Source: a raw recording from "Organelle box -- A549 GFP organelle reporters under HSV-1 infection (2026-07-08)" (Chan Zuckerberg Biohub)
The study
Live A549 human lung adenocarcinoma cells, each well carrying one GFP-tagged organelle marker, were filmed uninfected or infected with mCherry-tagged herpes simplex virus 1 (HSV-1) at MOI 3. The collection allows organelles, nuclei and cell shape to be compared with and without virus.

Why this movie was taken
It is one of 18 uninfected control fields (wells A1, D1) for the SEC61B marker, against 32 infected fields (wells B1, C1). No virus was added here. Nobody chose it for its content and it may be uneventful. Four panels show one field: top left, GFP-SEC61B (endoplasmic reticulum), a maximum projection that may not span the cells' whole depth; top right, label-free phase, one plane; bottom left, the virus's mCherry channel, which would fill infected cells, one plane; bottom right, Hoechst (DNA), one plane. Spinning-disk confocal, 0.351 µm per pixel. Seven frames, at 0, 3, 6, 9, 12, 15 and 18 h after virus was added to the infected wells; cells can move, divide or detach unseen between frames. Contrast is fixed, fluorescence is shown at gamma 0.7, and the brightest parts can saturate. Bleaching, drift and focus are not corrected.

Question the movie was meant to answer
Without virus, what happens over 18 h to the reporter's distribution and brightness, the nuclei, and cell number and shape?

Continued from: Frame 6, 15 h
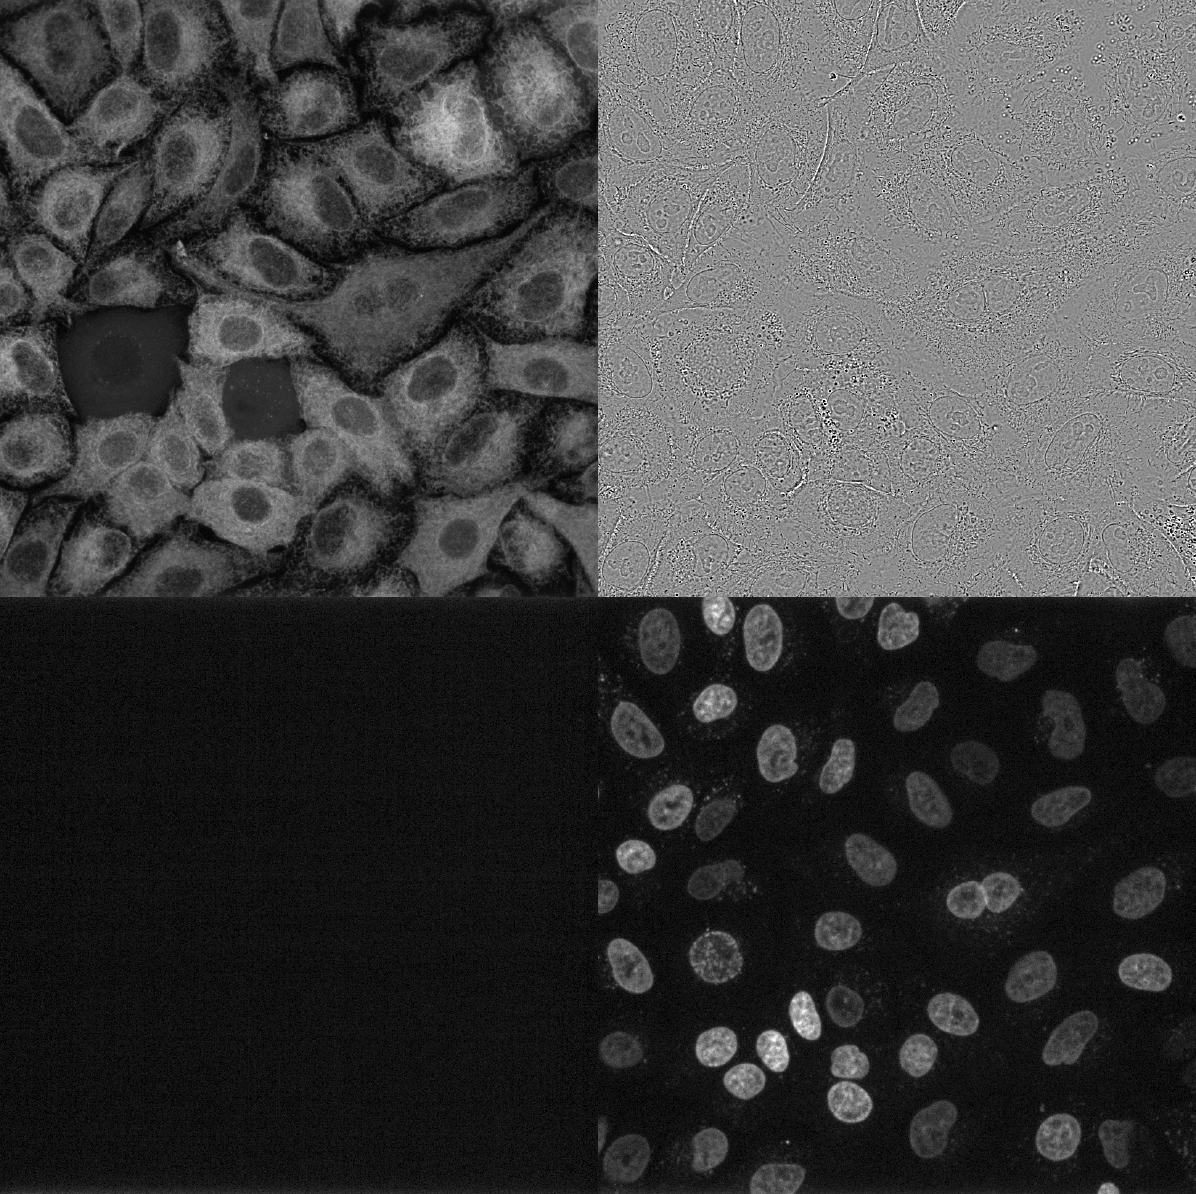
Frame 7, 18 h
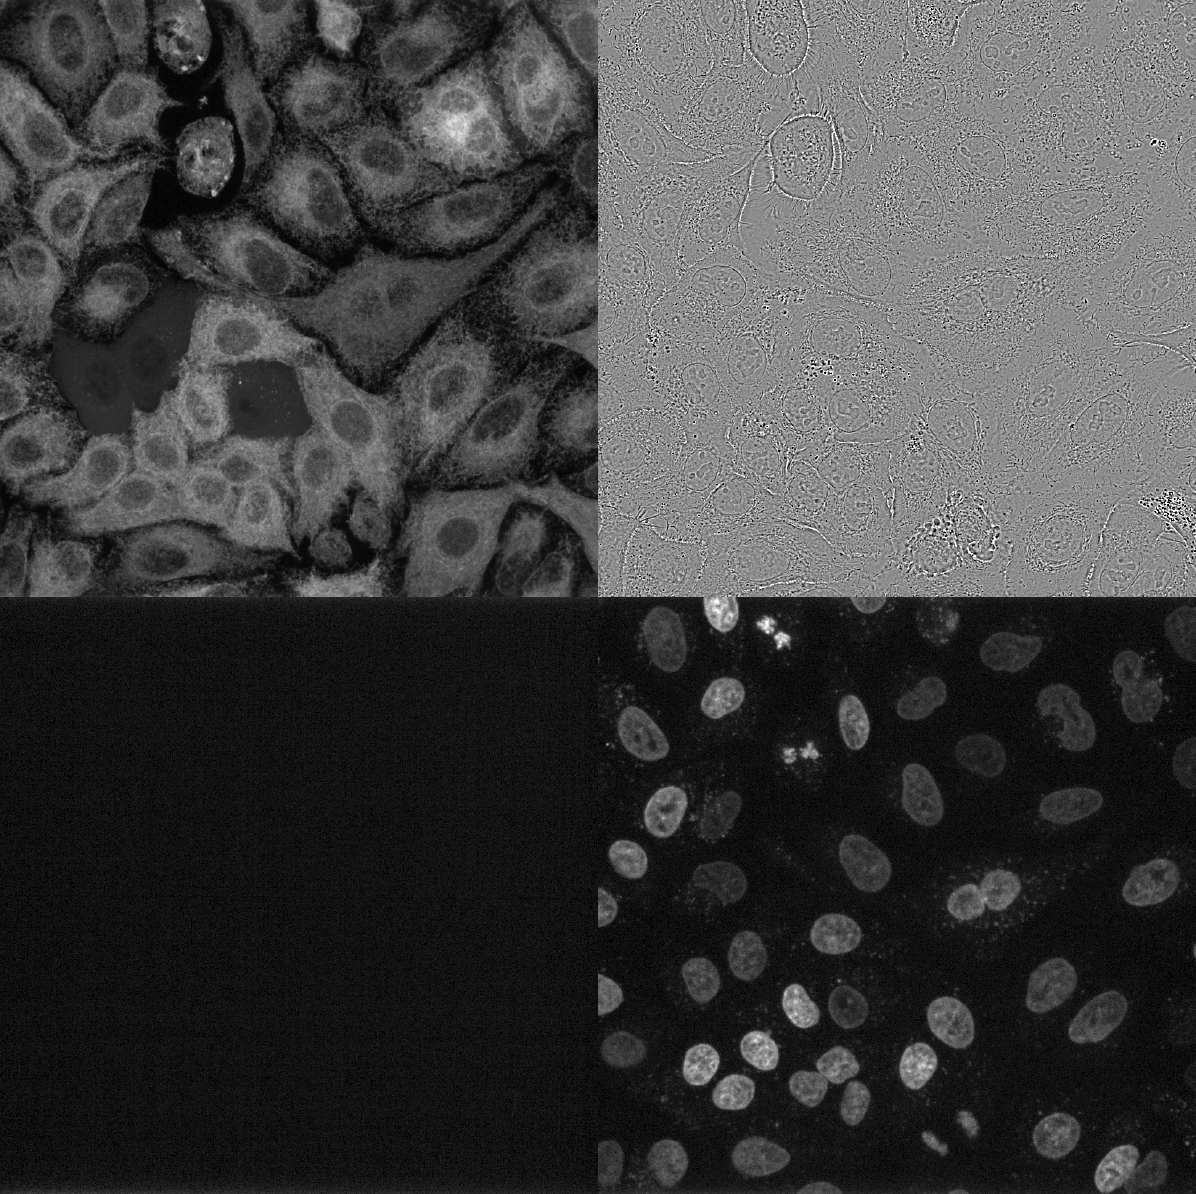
The uninfected A549 cells are still cycling at 18 h, and this frame catches several stages of mitosis. Near the top, two cells that had large, intact nuclei have rounded on retraction fibres. In each, the condensed DNA forms two branched clumps about 7 µm apart, so they may be in early anaphase, or in prometaphase or metaphase with a ring-shaped or disordered plate cut by the focal plane. Their ER has compacted, with bright internal streaks and patches at the cortex, probably sheets; in mitotic HeLa cells sheet ER also moves to the periphery (PMC13337110).

Near the bottom, one spread cell has become two small, blebbing bodies, each with a compact DNA bar, so it is in telophase or cytokinesis. The left dim cell has divided into two equally dim, network-free daughters, each with about half the parent's Hoechst signal, supporting prophase at 15 h. Both inherited the parent's lack of labelled ER, though one division cannot separate a heritable trait from simple sharing of its cytoplasm. The bright cell below the right dim cell has also apparently divided.

The binucleate cell remains undivided. Interphase ER stays perinuclear and lacy without a clear brightness change in this interval, and mCherry stays empty, so these changes reflect cell cycle and migration, not virus.

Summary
These A549 cells couple growth, division and migration to continual reshaping of the ER, where the Sec61 channel handles new secretory and membrane proteins. At 0 h they form a patchy layer with dense perinuclear ER and lacy margins. At 3 h they spread into gaps while one tapered cell rounds up; by 6 h two respread neighbours occupy its place, so it had probably divided. Further cells round, divide and flatten from 6 to 15 h, including the top-right cell that is in mitosis at 6 h and probably leaves two flat daughters at the border by 9 h. Most bare ground is covered by 15 h. At 18 h two cells are in mitosis with condensed DNA and compacted ER, and another pair is finishing division with a compact DNA bar in each body. Daughters regain perinuclear, lacy ER within one three-hour interval, so the rearrangement is reversible. One network-free cell gives two equally dim daughters at 18 h, which fits a lineage without the reporter, though shared cytoplasm would look the same. A granular body at the top right at 9 h is probably a dying or detached cell; its origin and fate are unresolved.

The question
The movie answers this partly, but clearly for the overall pattern. Interphase SEC61B stays perinuclear and lacy in all frames. The field's total reporter signal and its typical perinuclear level hold steady, but the mean over cell-covered ground falls about 20% from 0 to 18 h as cover rises from about 75% to 90%; two other control fields show a similar fall. Spreading thins the ER and could explain it, but uncorrected bleaching could contribute. Interphase nuclei remain intact and mostly oval; rounding, condensed DNA and ER compaction mark mitosis (6, 9, 12 and 18 h). By eye, nuclei rise from about 42 at 0 h to about 55 at 18 h, including edge nuclei, and division contributes alongside possible migration. Cells spread and then pack together (0 versus 15 h). mCherry stays empty throughout. Three-hour gaps and one field leave division rates and death uncertain.

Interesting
1. Strongly lobed nuclei are common at 0 h but less so by 9–15 h here; two other control fields show no such decline, so it may be particular to this field. Against the trend, both daughters of the bright upper-right cell that divided between 3 and 6 h develop deep nuclear notches by 18 h beside intense SEC61B signal, perhaps ER gathered near the centrosome. Confidence is moderate for the shapes, low for the cause. Track nuclear shape in 3D with centrosome and lamin markers.

2. The two mitotic cells at 18 h each have two branched DNA clumps about 7 µm apart and bright ER patches. They could be in early anaphase, or in prometaphase with a ring-shaped or multipolar arrangement, from genome instability, Hoechst or light stress. Confidence is low. Image spindle poles in z-stacks every few minutes, with Hoechst-free controls.

3. The large binucleate cell stays undivided for 18 h while neighbours divide, and at least three binucleate cells in another field of this well do the same. They may have arrested after failed cytokinesis, or simply cycle slowly. Confidence is high for no division, low for arrest. Test with longer imaging, a FUCCI reporter, and p53 or p21 staining.

